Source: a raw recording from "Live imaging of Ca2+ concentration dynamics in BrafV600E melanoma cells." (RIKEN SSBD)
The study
The authors ask what triggers Ca2+ transients in mouse tumour cells, used as a proxy for prostaglandin E2 secretion. They use intravital two-photon imaging, cultured cells and whole-mouse bioluminescence.

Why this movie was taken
It is one of a set of 3-minute recordings from six dishes of parental or Tbxa2r-knockout (no thromboxane A2 receptor) melanoma cells, filmed as medium and then receptor agonists were added. Here, serum-starved parental cells expressing GCaMP6s receive 100 nM I-BOP, a thromboxane A2 receptor agonist. Addition time is not recorded (inferred: around the start). The dish had medium about 8 min and 10 nM I-BOP about 4 min before (inferred); no washout is recorded. Wide-field, 40x. Left: GCaMP6s in grey, brighter when cytosolic Ca2+ rises, gamma 0.7. Right: dF/F, black (0) through red and yellow to white (1 or more). F is each pixel's 20th percentile over the movie; field-wide brightness changes were subtracted. Movement and focus shifts also appear there; a rise lasting the whole movie does not. 19 frames, about 10 s apart (4 s exposure), 0 to 182 s; 0.568 µm per pixel; binned 5 x 5, lightly smoothed. Brief events between frames can be missed.

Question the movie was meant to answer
Does cytosolic Ca2+ change in parental cells given 100 nM I-BOP, and if so in which cells and when?

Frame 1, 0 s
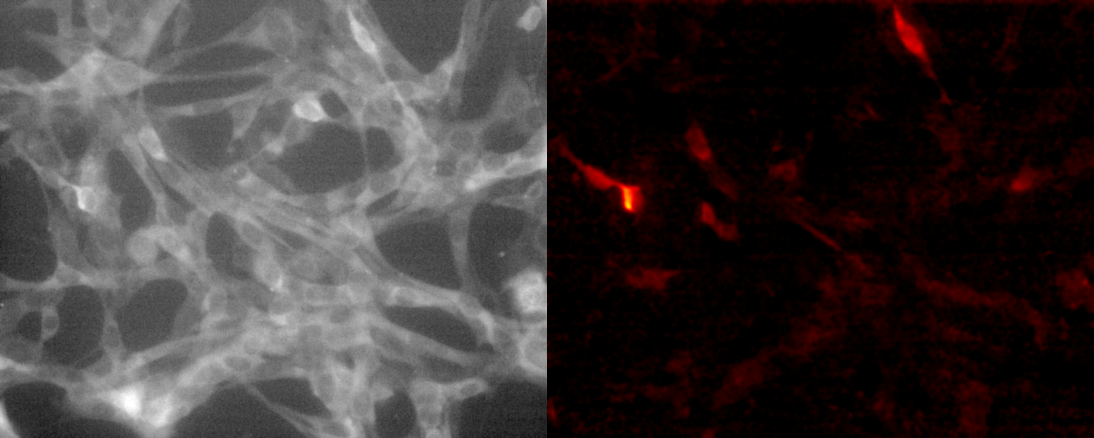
These mouse BrafV600E melanoma cells have spread into a network of overlapping, spindle-shaped cells with long processes and bare gaps between them. Their thromboxane A2 receptor typically couples through Gq to phospholipase C, which makes IP3. IP3 opens Ca2+ channels in the endoplasmic reticulum, and pumps then clear the cytosol, so a response can be a single transient or repeated ones. In many cells, raised Ca2+ also helps cPLA2 free arachidonic acid, the precursor of prostaglandin E2, which is why Ca2+ can serve here as a proxy for its secretion. I-BOP at 100 nM tests whether engaging this receptor is enough, and how many cells answer.

At this moment Ca2+ is elevated in only a few cells. GCaMP6s is clearly above its later low level in a cell with a thin process near the left edge and in an elongated cell at the top, with weaker rises in scattered neighbours. Most of the network sits near its own baseline. Several rounded or clumped cells are bright in GCaMP6s yet barely register in dF/F, so thickness, high expression or steadily high Ca2+ could explain them. The active cells may be firing spontaneously, still responding to 10 nM, or already answering the new dose; one frame cannot separate these.

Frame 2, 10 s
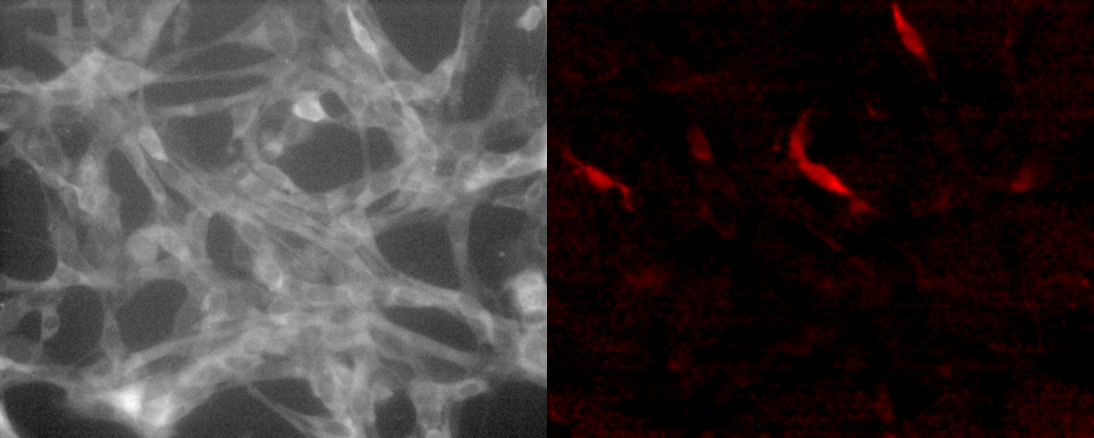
One more cell now raises its cytosolic Ca2+, while only some of the cells active at the start clear theirs. The newcomer is a long, curved cell, or possibly two touching end to end, bordering the central gap. It was near baseline 10 s ago, and GCaMP6s is now up along almost its whole length, as expected if released Ca2+ has spread through the cytosol. Sampling is too slow to show where the rise began.

The left-edge cell clears its cell body first: the bright cytosol around its nucleus loses most of its rise within 10 s, but its thin process stays almost as raised as before. Pumps in the endoplasmic reticulum and plasma membrane probably remove this Ca2+ faster than it enters; a process with fewer stores or more surface entry could lag, though this is a guess. A small pair of cells nearby also fades. The elongated cell at the top and a small cell left of centre stay raised, so their elevations last longer.

Adjoining cells do not join the newcomer, which argues against a synchronous, field-wide answer so far. Spontaneous firing or uneven sensitivity to I-BOP could both explain this.

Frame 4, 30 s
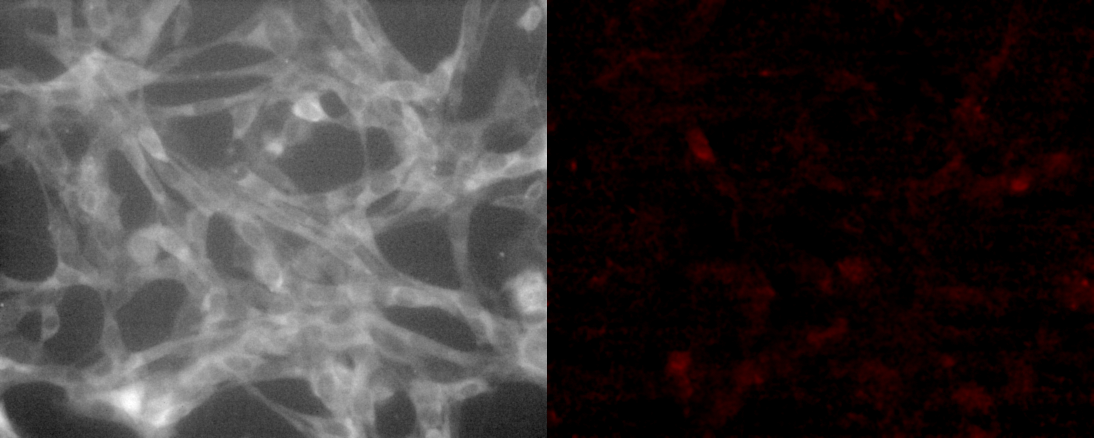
The cells that were firing have cleared their cytosolic Ca2+, and no new cell has fired strongly in their place. The left-edge cell is back near baseline by 20 s, when the elongated cell at the top has also lost most of its GCaMP6s signal. The curved cell stays high at 20 s, then falls almost to baseline by 30 s, so its transient lasted more than 10 s but less than 30 s. Its two segments rise and fall together, which fits one long cell or two coupled ones. Such brief pulses without a plateau suggest that release from stores, or Ca2+ entry, soon stopped and the pumps caught up.

One small cell left of centre remains modestly raised. Faint, diffuse patches in the lower network could be weak Ca2+ rises or slight focus drift.

The network is now quieter than at the start. If I-BOP is already present, it has not recruited the population; desensitisation by the earlier 10 nM dose, weak receptor signalling or late addition could each explain that.

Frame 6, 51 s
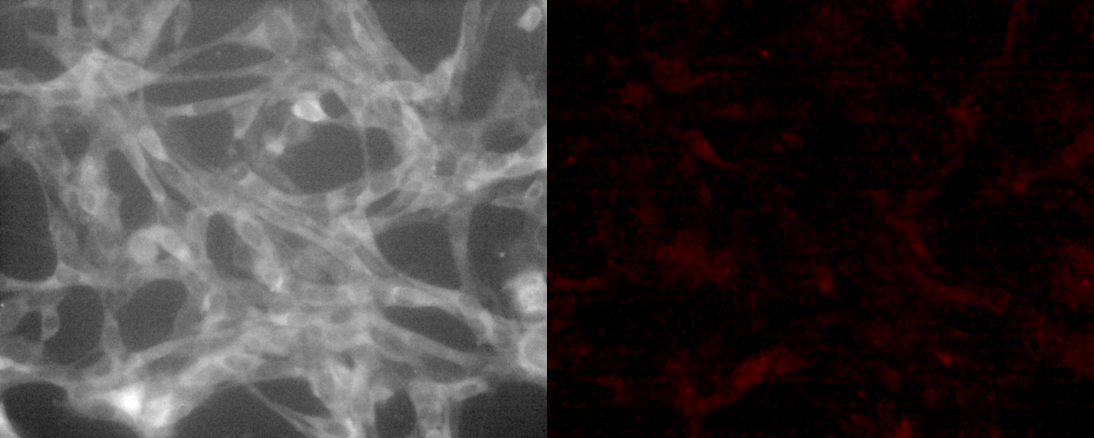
The network stays quiet: no cell launches a strong Ca2+ transient between 30 and 51 s, and those that fired strongly earlier remain near baseline. Their pumps are keeping pace with any Ca2+ leaking into the cytosol. The lack of repeats so far argues against rapid, regular oscillations in these cells, but leaves slower ones possible. The small cell left of centre clears more slowly: its modest rise has been declining since the start, and at 51 s somewhat more than half of it is gone. Slow clearance or lingering Ca2+ entry would fit.

A band of overlapping cells in the lower network looks faintly raised in dF/F at 40 and 51 s. However, the whole field, bare gaps included, also brightens slightly at 40 s, and relative to the rest of the network the band does not rise. It is therefore probably not a Ca2+ response.

If I-BOP was added near the start, most cells have had tens of seconds without a clear transient. That fits weak receptor coupling or desensitisation, but a steady rise throughout the movie would be hidden in dF/F.

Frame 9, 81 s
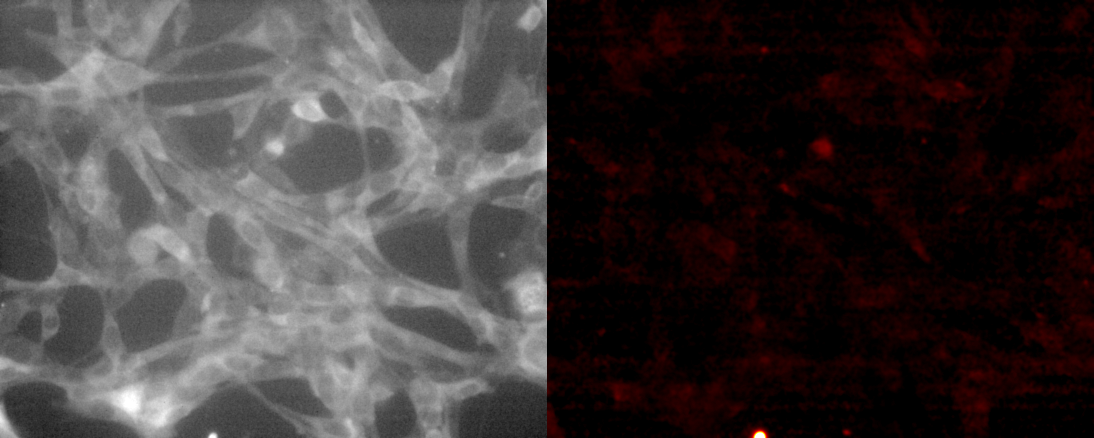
Most of the network stays near its Ca2+ baseline through 81 s, but one small, rounded cell at the left border of the central gap now shows a modest rise. It was quiet at 61 and 71 s, then its GCaMP6s brightened as a compact spot, while the spread cells beside it did not follow. The cell keeps the same outline and position as it brightens, which favours a local, cell-autonomous Ca2+ rise over a cell lifting or shifting in focus.

A much stronger signal appears at the lower edge, in a bare gap, faint at 71 s and intense at 81 s. It could be a firing cell cut off by the field, or a fluorescent fragment or loose cell drifting in, so I would not yet call it a transient.

The faint signal in the lower bundle shifts from frame to frame and has largely faded by 81 s, with no GCaMP6s brightening of its own beyond the small brightness swings of the whole field. It is therefore unlikely to be a Ca2+ response. Isolated activity like this still does not resemble a population-wide I-BOP response.

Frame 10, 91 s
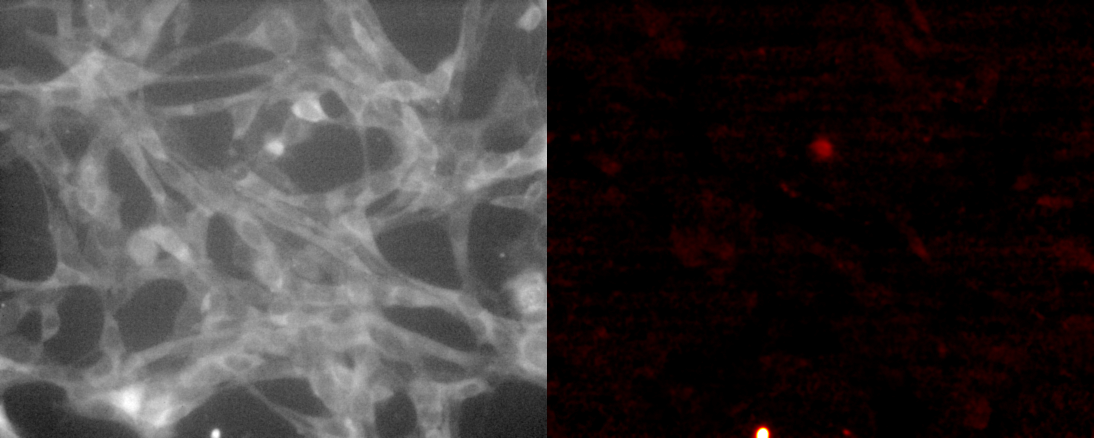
The small rounded cell at the border of the central gap is still raising its cytosolic Ca2+: its GCaMP6s is brighter at 91 s than at 81 s. Its rise therefore continues for more than 10 s, whereas the left-edge cell's body had lost most of its rise within one 10 s step. Continued store release or Ca2+ entry must be outpacing its pumps if this is Ca2+. The cell has kept its outline and place, so a change of focus is a less likely explanation. Its spread neighbours still do not follow.

Elsewhere the network stays quiet. No additional cell starts a clear Ca2+ transient, and the faint, scattered dF/F of 81 s mostly fades as the whole field dims slightly.

The intense object at the lower edge has moved further into the bare gap. That favours a drifting fragment or loose cell over a fixed cell firing, so it probably says nothing about the response to I-BOP.

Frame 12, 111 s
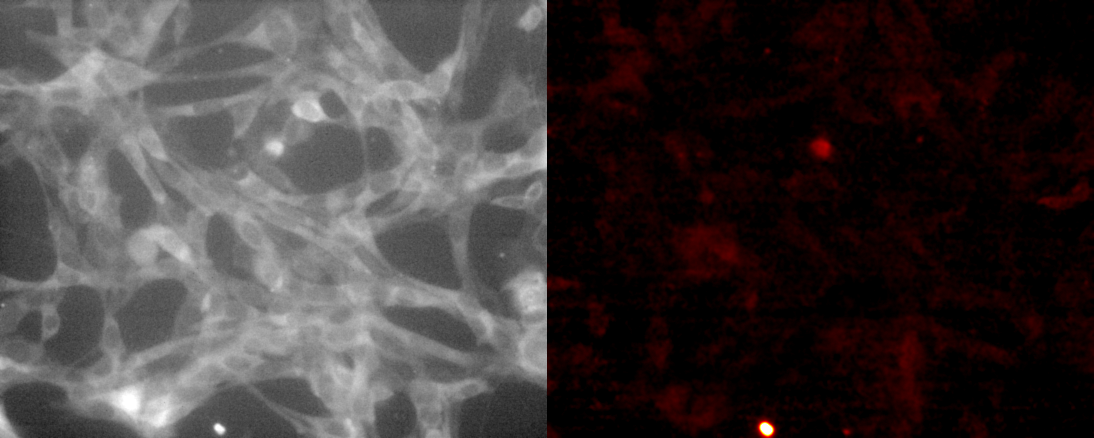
The small rounded cell beside the central gap reaches its highest Ca2+ signal at about 101 s and is slightly lower at 111 s. It took 20 to 30 s to rise to this peak, much slower than the curved cell's onset within 10 s, and it is still well raised after the time in which the curved cell had finished its whole pulse. Prolonged Ca2+ entry or repeated store release, with slow clearance, would fit.

The network still launches no strong Ca2+ transient. Faint dF/F becomes more widespread, especially in the upper left, around the rounded clump left of centre and in the lower bundle. The bare gaps brighten over the same frames at least as much as the cells, so most of this is probably a field-wide brightness change that was not fully removed, although a weak Ca2+ rise in some cells cannot be excluded. An upper-right patch at 101 s has largely faded by 111 s. A slender cell near the right edge is weakly raised and the signal extends along it by 111 s, so it is a better candidate for slow Ca2+ elevation, though slight movement could mimic it.

The intense object is now fully inside the bare gap and still moving, strengthening the case for a loose fragment or cell.

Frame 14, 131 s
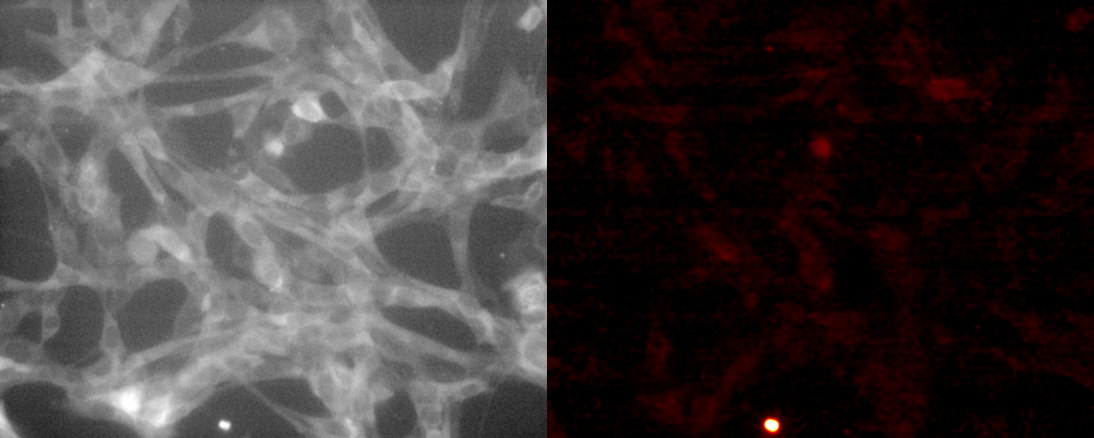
The small rounded cell beside the central gap is now clearing its Ca2+: its signal has fallen steadily since 101 s and by 131 s about half of its rise is gone. Its outline and position have not changed, so pumps gradually overtaking release or entry explain the fall better than a shift in focus. This clearance is much slower than in the curved cell, which fell almost to baseline within one 10 s step.

The network fires no strong Ca2+ transient through 131 s, so there is still no sign of a population-wide I-BOP response. The slender cell near the right edge weakens by 131 s. A slow, small Ca2+ rise that its pumps were clearing would fit, as would a brief shift in position.

An elongated cell in the middle of the network shows faint dF/F at 121 and 131 s that follows its outline, but it hardly brightens relative to the field as a whole, which is near its brightest here. A cell in the upper right rises slightly more than its surroundings at 131 s and could be releasing a little Ca2+. Neither amounts to a clear transient.

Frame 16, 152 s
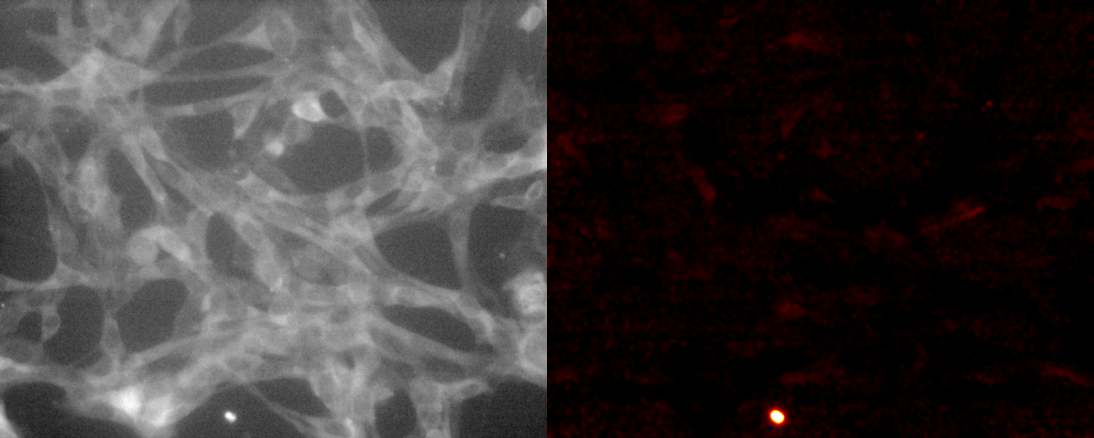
The small rounded cell beside the central gap keeps clearing its Ca2+. Its signal continues the gradual fall that began after 101 s, and by 152 s only about a quarter of its peak rise remains. The whole event has lasted more than a minute, with a rise of 20 to 30 s and a slower decline. That fits Ca2+ release or entry that slowly subsided while the pumps caught up; the cell's unchanged outline and position make settling back into focus less likely. Its neighbours never joined.

The weak signals in the elongated middle cell and the upper-right cell largely disappear by 142 s, so neither became a transient. Faint signal across much of the network recedes by 152 s as the whole field, bare gaps included, dims again, so it gives no good evidence of a shared slow Ca2+ rise. A thin streak appears at 152 s along processes above the right-hand gap, without clear GCaMP6s brightening. Slight movement of a process probably explains it better than a Ca2+ rise.

There is still no strong transient or population-wide answer to I-BOP.

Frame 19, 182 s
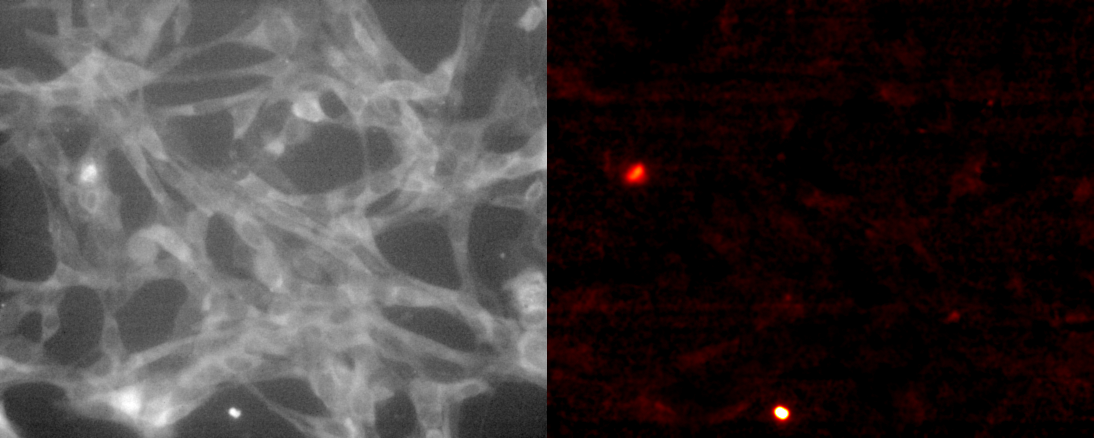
A single small cell in the left part of the network now starts a Ca2+ transient, the strongest new rise in any attached cell since the opening 30 s. It was at baseline through 172 s, and at 182 s its GCaMP6s is more than half as bright again, so the rise took 10 s or less. Rapid store release, probably through IP3-gated channels, would fit. The cell brightens in place, within the small oval it already occupied, and the recording ends before any clearance can be seen.

This cell lies against the body of the left-edge cell that was active at 0 s, with their centres less than 10 µm apart. That neighbour and the other cells touching it are still near baseline, so no spread is visible yet; with only one frame after onset, a slower spread cannot be excluded.

Elsewhere the network remains near baseline. The small rounded cell beside the central gap has finished clearing its Ca2+ by 172 s, and the streak above the right-hand gap is gone by 162 s, as expected for slight movement.

Across three minutes, then, a few parental cells fire at scattered times, without a synchronous response. This late event could be spontaneous or a delayed response to I-BOP; without the addition time or a matched unstimulated rate, this movie cannot decide.

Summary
In these melanoma cells, a thromboxane A2 receptor that couples through Gq would make IP3 and release Ca2+ from the endoplasmic reticulum, after which pumps restore baseline. That pathway is known from other work; this movie shows only cytosolic Ca2+. At 0 s a left-edge cell and an elongated cell at the top have high Ca2+, with weaker rises in a few others. A curved cell beside the central gap joins them at 10 s. All three strong signals have largely cleared by 30 s, so these cells remove Ca2+ within tens of seconds; a small cell left of centre clears a weaker rise over more than a minute. The network then stays mostly quiet. One small rounded cell beside the central gap raises its Ca2+ from 81 s, peaks near 101 s and declines gradually to baseline by about 172 s. A small cell on the left brightens abruptly at 182 s. Faint, shifting patches elsewhere mostly follow small brightness changes of the whole field, bare gaps included. The intense object in the lower gap moves about 10 µm per minute and is only 5 to 6 µm across, as a loose fragment might be.

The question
Partly. Cytosolic Ca2+ does change, but in few cells and at scattered times: the left-edge and top cells (0 s), the curved cell (10 s), the small rounded cell (81 to about 162 s, modest), and the small left cell (182 s). The frames from 30 to 172 s show no strong transient in attached cells and no synchronous population response. This movie alone cannot show that I-BOP caused these events, because the addition time is unrecorded. Companion recordings help but do not settle it. Given medium about 8 min earlier, the same field showed only slow, diffuse brightening and no comparably strong single-cell transient. Two other parental dishes given 100 nM I-BOP had more cells firing in the first 40 s, and one knockout dish, which is sparser, had no comparable early burst. Yet parental cells in another dish fired before any addition, so spontaneous activity remains possible. I-BOP acts at the human receptor with an EC50 near 2 nM [PMC13039517], and human receptors in HEK cells desensitise to repeated agonist [PMC2680961], so the earlier 10 nM dose may have blunted this one. A synchronous response before recording, brief events between frames, and a movie-long rise could all be missed.

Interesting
1. Ca2+ kinetics differ between cells. The strongly active spread cells clear within about 30 s, whereas the small rounded cell rises over 20 to 30 s and takes about a minute to fall. It may have slower clearance, prolonged Ca2+ entry, or be dying or dividing. Confidence is moderate that the slow rise and fall are real, because the cell keeps its outline and position, and low for the cause. A ratiometric Ca2+ sensor with a nuclear and viability dye, imaged faster, would test it.

2. Strong Ca2+ rises do not visibly spread to touching neighbours, although the curved cell's two segments rise together. Cells may be weakly coupled, with an occasional coupled pair. Confidence is moderate for the lack of spread during the opening events, low for the one at 182 s, which has no later frame, and low for coupling. Uncaging IP3 in one cell, with membrane labelling and a gap-junction blocker, would test it.

3. The cell firing at 182 s touches the body of the left-edge cell that was active at 0 s, but it is a separate cell. Two neighbours firing three minutes apart could mark a local hotspot, a delayed signal between them, or chance. Confidence is high that they are different cells, low for any link. Longer recordings with single-cell tracking, before and after vehicle, would test it.

